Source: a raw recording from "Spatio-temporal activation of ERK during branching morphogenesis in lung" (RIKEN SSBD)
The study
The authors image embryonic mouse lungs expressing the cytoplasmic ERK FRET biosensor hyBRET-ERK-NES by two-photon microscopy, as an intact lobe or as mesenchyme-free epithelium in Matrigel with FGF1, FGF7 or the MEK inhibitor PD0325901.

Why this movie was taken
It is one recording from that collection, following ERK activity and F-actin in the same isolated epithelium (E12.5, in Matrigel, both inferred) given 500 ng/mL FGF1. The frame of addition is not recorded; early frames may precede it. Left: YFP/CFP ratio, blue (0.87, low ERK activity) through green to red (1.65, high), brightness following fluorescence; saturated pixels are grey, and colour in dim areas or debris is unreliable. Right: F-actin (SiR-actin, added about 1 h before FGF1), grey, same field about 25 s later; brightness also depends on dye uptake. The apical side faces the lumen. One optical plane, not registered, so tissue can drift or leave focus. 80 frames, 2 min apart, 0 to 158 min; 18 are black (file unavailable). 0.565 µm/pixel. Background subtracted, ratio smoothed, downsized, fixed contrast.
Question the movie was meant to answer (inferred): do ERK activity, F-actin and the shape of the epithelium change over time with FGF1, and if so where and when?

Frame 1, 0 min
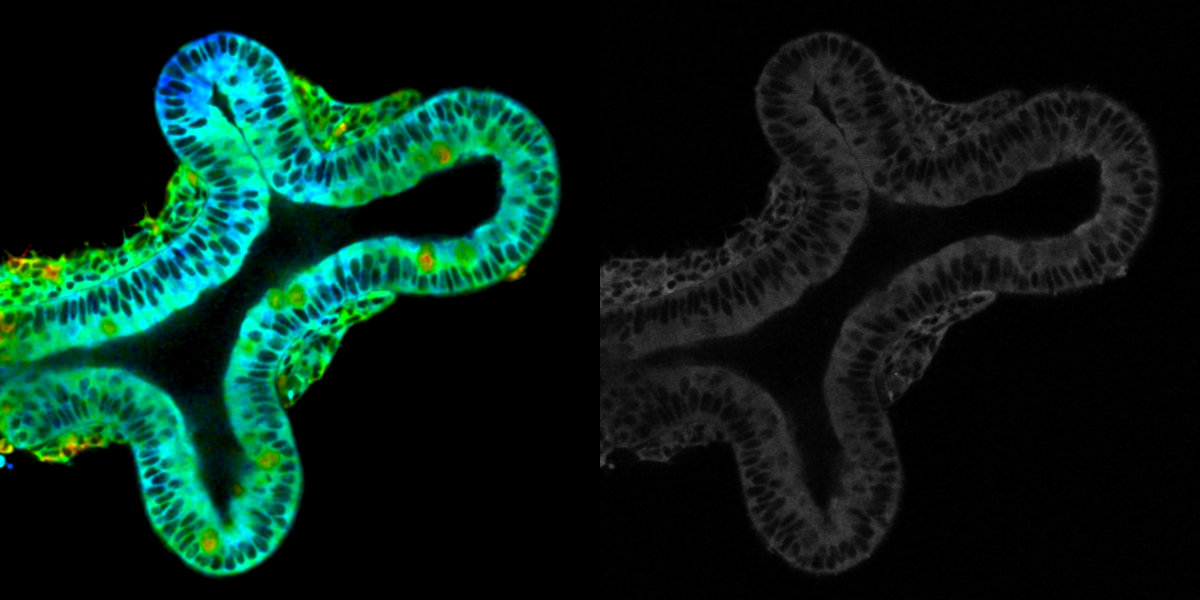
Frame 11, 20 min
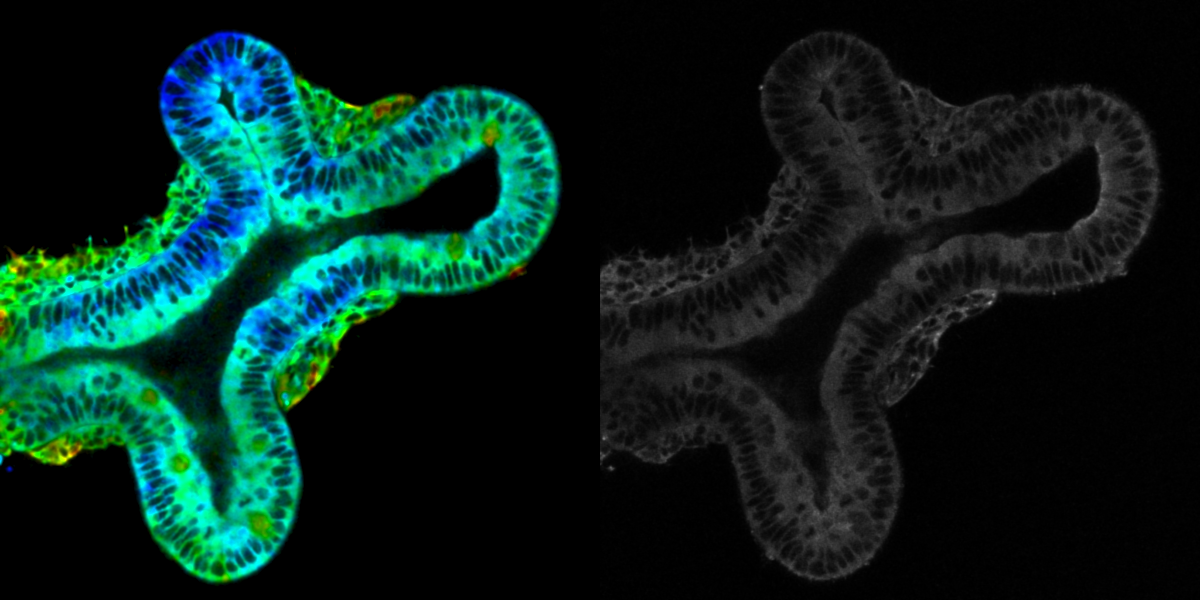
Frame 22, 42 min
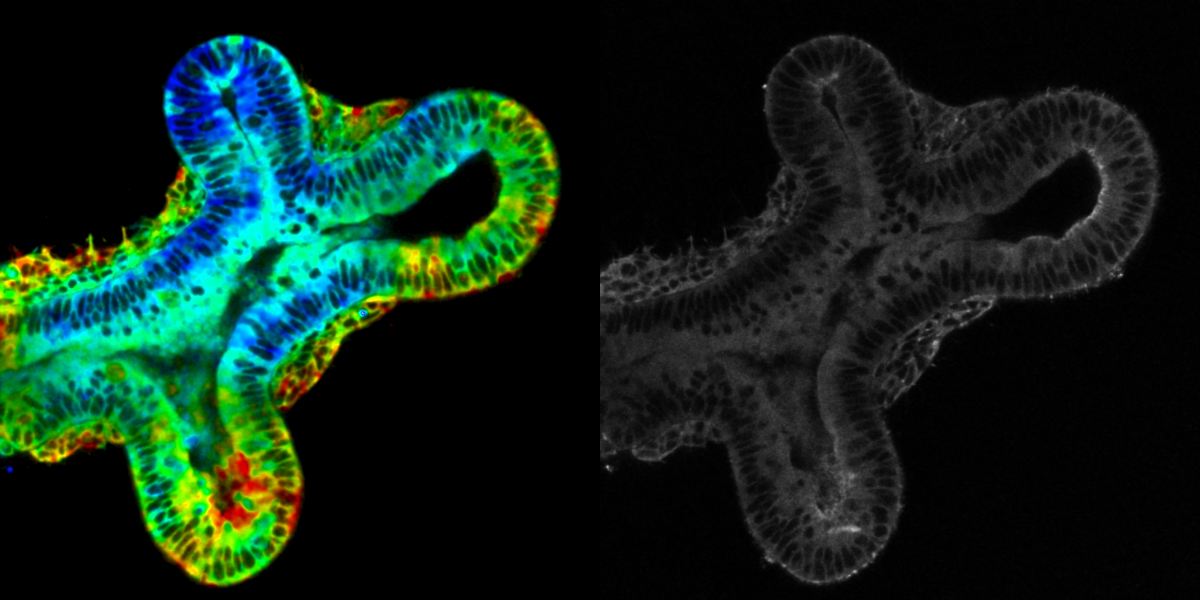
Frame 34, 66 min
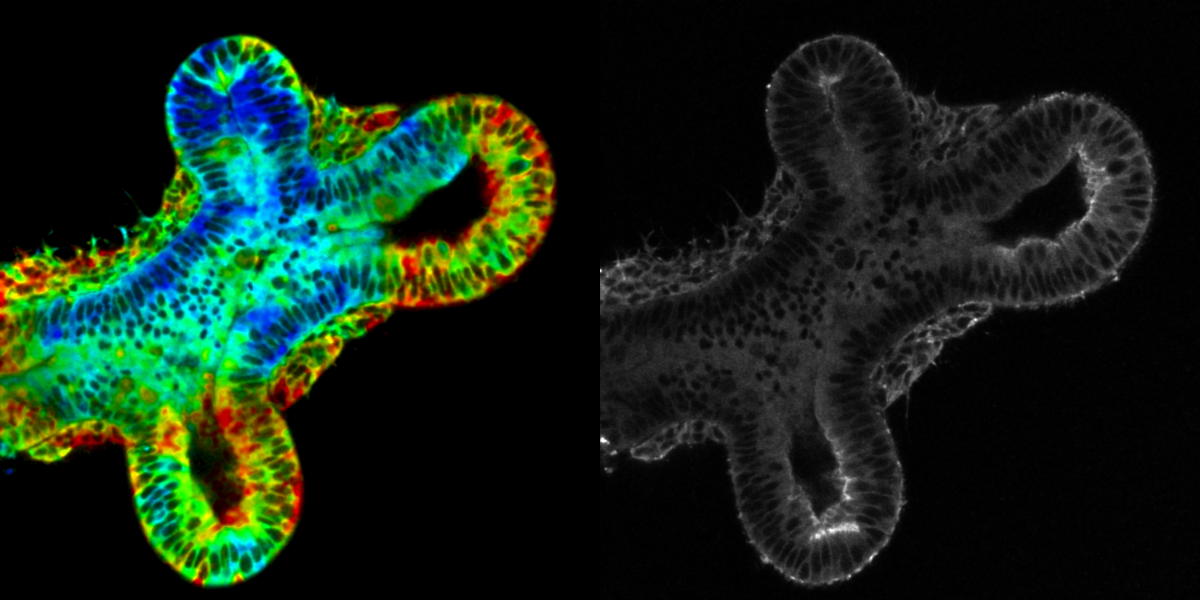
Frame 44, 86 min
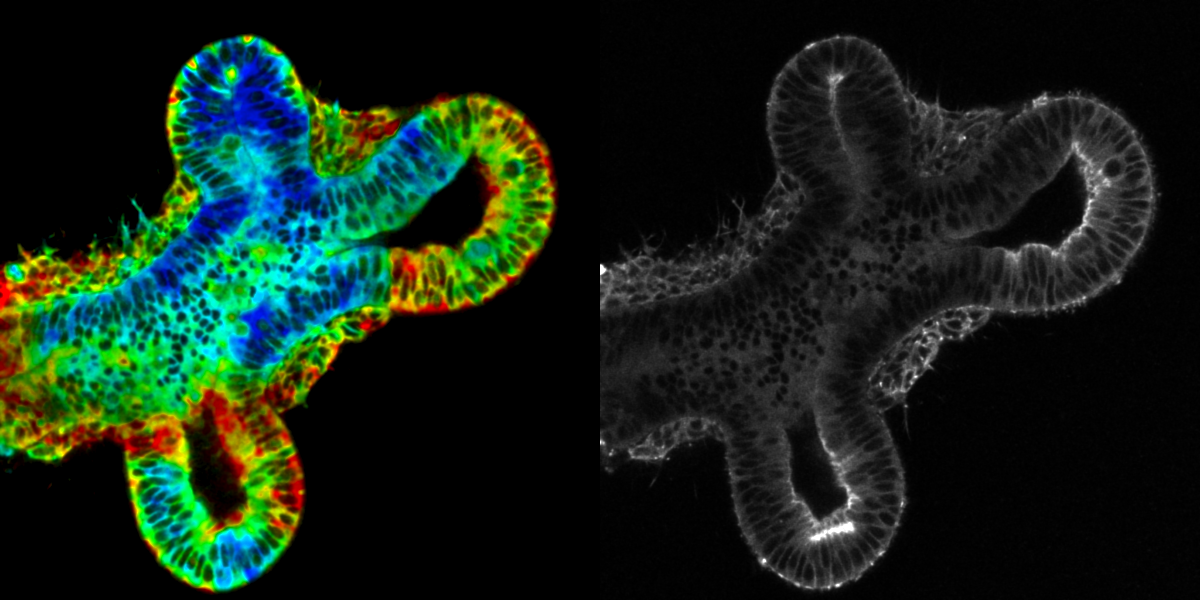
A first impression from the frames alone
The early ERK decline maps onto the regions that later fail to respond, suggesting a prepattern of competence. Seen: between 0 and 20 min the ratio falls most in the slit-lumen bud and the cleft walls, while the other two bud tips hold their level. From about 24-26 min the regions that held their level switch on, and most of the regions that fell stay low through 54 min and later. Known: FGF receptor level, Sprouty or DUSP feedback and ligand access can all set ERK competence. Inference: whatever causes the spontaneous decline (loss of native ligand, low receptor level or high phosphatase) may also decide who answers the added ligand. If so, the pre-stimulus slope would forecast the response domain, which curvature alone does not. A shared optical or access gradient is the main alternative.

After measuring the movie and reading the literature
Lung regions losing ERK early later ignore FGF1
In one isolated embryonic mouse lung epithelium, only 2 of 31 wall patches whose ERK signal faded in the first 20 minutes later switched on, against 35 of 40 that held steady, but most fading patches lay under leftover mesenchyme or in a single bud, so this has not been shown to be a built-in map of who can respond.

Two necessary tests are missing or adverse. There is no replicate explant and no logged FGF1 addition. The MEK-inhibitor movie is not a clean control: its six tracked regions show no mean decline, but 26 of 162 denser, untracked patches fall more than 0.04 in 20 min, against 63 of 219 here by the same static measure. Part of the decline may not be ERK.

The pattern itself is present. I tracked wall patches around the outline. From 0 to 20 min the ratio fell by about 0.06 in the slit-lumen bud, upper stalk and right cleft; the wide tip and lower bud changed by less than 0.02. By 110 min, 2 of 31 falling patches, 8 of 23 intermediate ones and 35 of 40 holding ones had responded. No circular shift of the profile matched the correlation (0 of 172), and slope still relates to rise once starting ratio is allowed for. The lower stalk, flat early, responded mostly at 56-72 min. The wide bud's upper wall, nearly flat, never did.

What is not shown is that the slope marks competence. Of the 31 falling patches, 20 lie under leftover mesenchyme and most of the rest form the slit bud; outside both, only 4 fell and 2 of them responded. By 54 min slope adds nothing to mesenchyme cover plus starting ratio; a small gain by 110 min used a window chosen afterwards. The level at 16-22 min predicts as well as the slope, and slope does not grade amplitude within responders. The fall was already fastest at frame 1, so it may be the tail of an earlier event.

Processing: the ratio was smoothed, downsized and colour-coded, and I assumed a linear colour scale. There is no projection; one plane was imaged. Colour clipping is negligible early. Focus or depth change is not excluded, especially in the slit bud, where brightness fell 10%; the upper stalk and right cleft changed only 2-3%.

My preferred reading is intrinsic regional state (about 0.35), barely ahead of mesenchyme or ligand access (0.30). The slit bud, bare and most convex yet failing, is the one domain that speaks against both cover and curvature. The nearest paper I opened, PMC11364422, reports curvature-dependent steady-state ERK in this preparation; PMC6156511 reports higher p-ERK in tips than clefts. New here is only the trajectory before the response, in one explant; the source preprint could not be read. The deciding experiment is several fully cleared explants with logged addition, labelled ligand, and staining for Fgfr2b, Spry2, Dusp6 and Sox9.

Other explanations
1. Residual mesenchyme or ligand access (0.30). For: by 54 min, 0-1 of 40 covered patches responded against 36 of 54 bare ones; cover alone R2 0.37 against 0.215 for slope; slope adds nothing to cover plus start by 54 min (gain 0.006, p 0.51). Against: the bare slit bud (cover 0.06) falls and fails; 6 covered patches respond by 110 min, all among the 8 covered holders, with 0 of 20 covered fallers; by 110 min slope adds R2 0.065 (p 0.02, window chosen after the early null).

2. Non-ERK ratio change: depth, focus, bleaching, saturation (0.18). For: the lumen fills in; slit-bud intensity falls 10%; intensity slope vs ratio slope rho 0.34; under the MEK inhibitor 26 of 162 patches fall and 12 of 162 rise more than 0.1, and mesenchyme rises from 1.09 to 1.31. Against: strong decliners barely change in intensity. The inhibitor patches were untracked and include edges, and MEK may still have been shutting down.

3. Geometry, curvature or lumen state (0.12). For: several tips are convex. Against: the most convex bud failed; curvature vs rise rho 0.31, p 0.29.

4. FGF1 present from frame 1, or holders' responses masking a decline (0.05). Not excluded, as addition time is unknown. Against: 0-12 min slopes give the same result; most responder onsets are at 24-48 min.

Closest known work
Nearest, PMC11364422 (opened): ERK FRET in mesenchyme-free lung epithelium after 18 h with FGF10; ERK correlates with curvature (R2 0.41 at E12.5), and cyst-to-cyst variation suggests intrinsic reactivity of segments. Same: tissue, type of reporter, regional responsiveness. Differs: steady state only. Left as new: the trajectory before the response, and a convex bud that fails.

PMC6156511 (opened): p-ERK higher in E12.5 bud tips than in cleft. Differs: fixed tissue, intact lung, no added ligand.

PMC6351499 (opened): FGF10/FGFR2b signalling maintains SOX9 tips. Differs: no live ERK, no prediction.

PMC6057930 (opened): basal ERK and variable EGF responses in HEK cells. The passages read show no forecast from basal trend.

PMC3774369, PMC4670727, PMC2263027 (abstracts only): heterogeneous ERK responses; FGF10 maintains distal epithelium.

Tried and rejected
- Curvature as sole predictor: not significant.
- Graded slope-amplitude relation within responders or early non-responders: absent.
- Slope beyond cover plus start by 54 min: no gain.
- Bright round cells driving slopes: excluding outlier pixels left the result similar.
- Low-end colour clipping: at most 2.4% of slit-bud pixels by 20 min, and it would understate the fall.
- My earlier claim that the decline is absent under MEK inhibition: withdrawn after the denser measurement. A check returned no output and was rerun as a check.
- Mesenchyme onset as a ligand clock: rejected, because mesenchyme ratio rises under the inhibitor too.

